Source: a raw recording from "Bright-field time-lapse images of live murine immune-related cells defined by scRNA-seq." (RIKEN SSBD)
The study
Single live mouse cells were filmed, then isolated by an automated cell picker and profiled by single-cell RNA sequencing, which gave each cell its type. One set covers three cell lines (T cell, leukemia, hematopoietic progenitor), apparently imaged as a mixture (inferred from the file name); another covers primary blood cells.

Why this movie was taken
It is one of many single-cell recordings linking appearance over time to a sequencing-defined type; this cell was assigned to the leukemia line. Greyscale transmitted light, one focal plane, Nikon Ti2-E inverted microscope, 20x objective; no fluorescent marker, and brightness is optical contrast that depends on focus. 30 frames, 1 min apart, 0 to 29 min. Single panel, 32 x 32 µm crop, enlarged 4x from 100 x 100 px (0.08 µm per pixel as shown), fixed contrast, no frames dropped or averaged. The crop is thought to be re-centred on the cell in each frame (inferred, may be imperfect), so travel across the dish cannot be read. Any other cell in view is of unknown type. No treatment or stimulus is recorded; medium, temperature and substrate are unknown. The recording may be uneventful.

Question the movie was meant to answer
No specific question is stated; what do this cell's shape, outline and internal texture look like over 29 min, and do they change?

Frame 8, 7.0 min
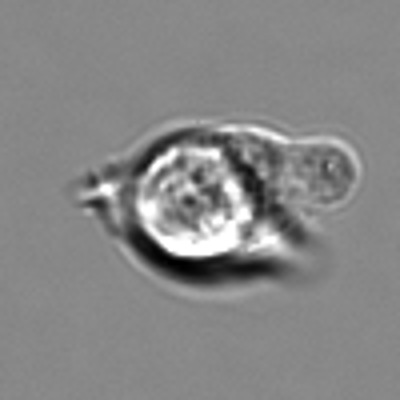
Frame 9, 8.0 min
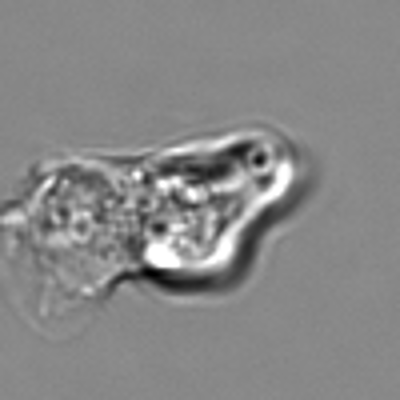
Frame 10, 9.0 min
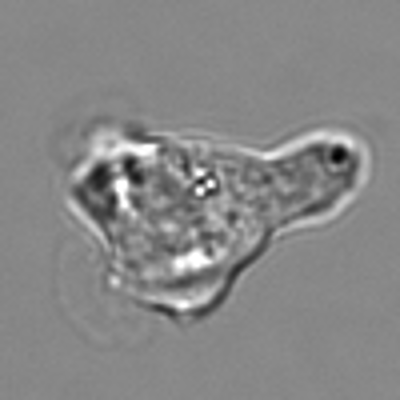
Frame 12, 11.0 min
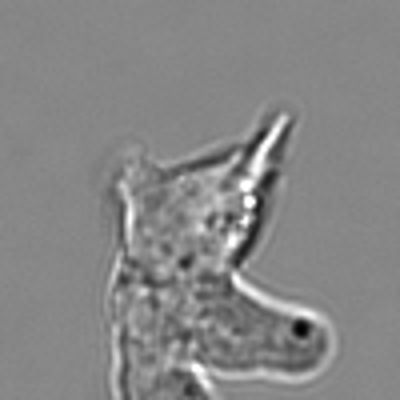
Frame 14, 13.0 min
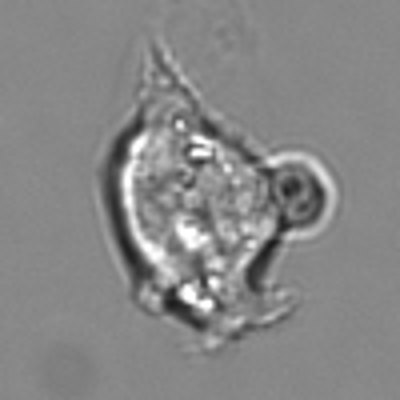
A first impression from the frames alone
Crumpled membrane may mark where the next protrusion opens. Seen in four cases: the bright strand at 7 min lies at the end that respreads at 8 min. The tapered pleat at 11 min is replaced by a broad limb at 12 min. A knob at 15 min lies near the end that advances at 16 min. Folds and spikes at 19-20 min are on the side that carries a large flap at 21 min. Inference: stored surface from compaction gives a local membrane reservoir that biases the next front. Counterexample: the spike and folds at 13 min led to retraction. Cases were picked after the fact, and active ruffles would also look like folds.

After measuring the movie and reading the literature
Edge folds show no link to next protrusion
The wrinkles and spikes at the edge of this one crawling leukemia cell are real, but when all the marked ones are counted they do not show where the cell will push out next, although a weak effect could have been missed.

The test this idea needs, blind scoring of folds in many cells, was not done. What follows is unblinded scoring of one cell, and my automatic fold detector failed its own check, finding only 4 of 29 hand-marked folds.

A cell that rounds up and respreads must put its spare surface somewhere. The first reader proposed that crumples at the edge mark where the next protrusion opens. The crumples are there: strands, knobs, pleats and spikes stand well above background. The predictive rule is not supported.

Two things make such a rule easy to see. The outline gains 19 to 106 um2 a minute with up to three marked folds, so some fold often lies near some advance. And the crop follows the whole cell in some frames and the granule in the trailing lobe in others, with the cell sometimes cut by the border. I aligned frames by outline overlap and by the granule.

Some named folds do precede spreading: the strand at 7 min, the bottom folds at 13 min, weakly the pleat at 11 min. Others do the opposite: a second frill at 11 min and the left knob at 15 min gain nothing, and the 13 min spike withdraws. The flap credited to 21 min is already out at 19-20 min.

Over all hand-marked folds, the next advance beats its own chance level in 6 of 17 transitions by overlap and 8 of 15 by the granule; in uncut frames, 3 of 10 and 5 of 8. None differs from chance. Simulations say a rule holding for half the folds would have been detected 85% of the time, one for a quarter about half the time, and less in uncut frames. Folds lie nearer the next retraction by overlap (12 of 17, p=0.03), but not by the granule (7 of 15).

One of five other movies, leukemia cell plate14_40, does show thin features near the next advance (p=0.0002). They lie equally near the advance just made (7 of 13 favour the next), as active ruffling predicts. Against that, a test inside the front half alone is still positive at one detector size (9 of 9), though not at another (3 of 8). Cause is untested in label-free images.

The biology is familiar: neutrophil wrinkles supply membrane locally, blebs are reported to use unfolding invaginations, ruffles become the next pseudopod in Dictyostelium, and recent sites are remembered. The record says nothing on folds and no source paper was found.

The likeliest account is selection after the fact on top of ordinary ruffling and retraction. A weak reservoir bias is not excluded.

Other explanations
These overlap and do not sum to 100%.
1. Stored membrane biases the next front (reader's idea), about 8%. For: folds at 7 and 13 min (bottom) and the plate14_40 link. Against: chance-level hand count here; plate14_40 features are as near the past advance as the next.
2. Folds are retraction remnants, about 35% as a contributor here. For: retraction excess with overlap alignment (12 of 17, p=0.03). Against: absent with granule alignment and lobe excluded (7 of 15, p=0.32); thin parts lose area easily, so partly geometric.
3. Folds are active ruffles on a persisting front, about 50% for plate14_40. For: past and next advance equal (0.743, 0.764), decay a step later (0.40), sheets opposite a stable tail. Against: no actin marker; the front-only result at one size shows more than front-rear polarity.
4. Crop switching, border cuts and alignment hide a real link, about 15%. For: the crop target switches; some frames are cut; power on uncut frames is only 0.55 for a half-strength rule. Against: two alignments and the uncut subset agree on no link.

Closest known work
Nearest: PMC5575107 (opened, passages). Neutrophil surface wrinkles act as a membrane reservoir, lost locally around the phagocytic cup and in the spread tail. Same: local unfolding supplies shape change. Differs: sub-microscopic wrinkles measured by a FRAP variant; the passages read do not show that wrinkles choose the next site. Nothing is left as new here, since the predictive rule is not supported.
PMC2668753 (opened): in Dictyostelium, ruffles at the base of a pseudopod become the next one; de novo ones start slender and widen. Same: ruffle or thin extension before a broad one, as read at 11 to 12 min. Differs: ordered active pseudopods, not surplus membrane.
PMC7877599 (opened): memories of ~20 s and ~2 min keep pseudopods at recent positions and at the front, similar indicators in neutrophils. Differs: folds not scored in the passages read.
PMC9337749 (opened): review stating bleb growth depends on unfolding invaginations, citing Goudarzi 2017 (PMC5939956, could not be opened).
PMC5532237 (opened): bleb sites predicted from cell contour in Dictyostelium. Differs: concavity and tension.
PMC4807848 (abstract only): rounded cells store excess surface in bleb-like protrusions.

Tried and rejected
Automatic detection in this cell: next advance at chance (p=0.38 to 0.72 over all settings), but set aside because it finds 4 of 29 hand-marked folds. It also gave a next-retraction excess (p=0.06 to 0.12; 0.03 at the large size; none with granule alignment, lobe excluded, p=0.62) and, with granule alignment only, thin features where area had just been gained (0.613 vs 0.353, p=0.0025); overlap gave 0.343 vs 0.351, or p=0.07 with the lobe excluded. None is relied on.
Nulls: rotation for the hand marks; rotation and time shuffle for the detector. Hand marks at 30 deg: advance p=0.55 to 0.94; retraction p=0.007 to 0.13.
P values are uncorrected for many tests.
Could not be run: blind scoring by independent readers, frame intervals below 1 min, membrane, tension or actin labels.
Data handling: single plane, no projection or frame averaging. The 32 um re-centred crop, border cuts, defocus and 1-min sampling can create or hide apparent links; picking excerpts after the fact can create one.

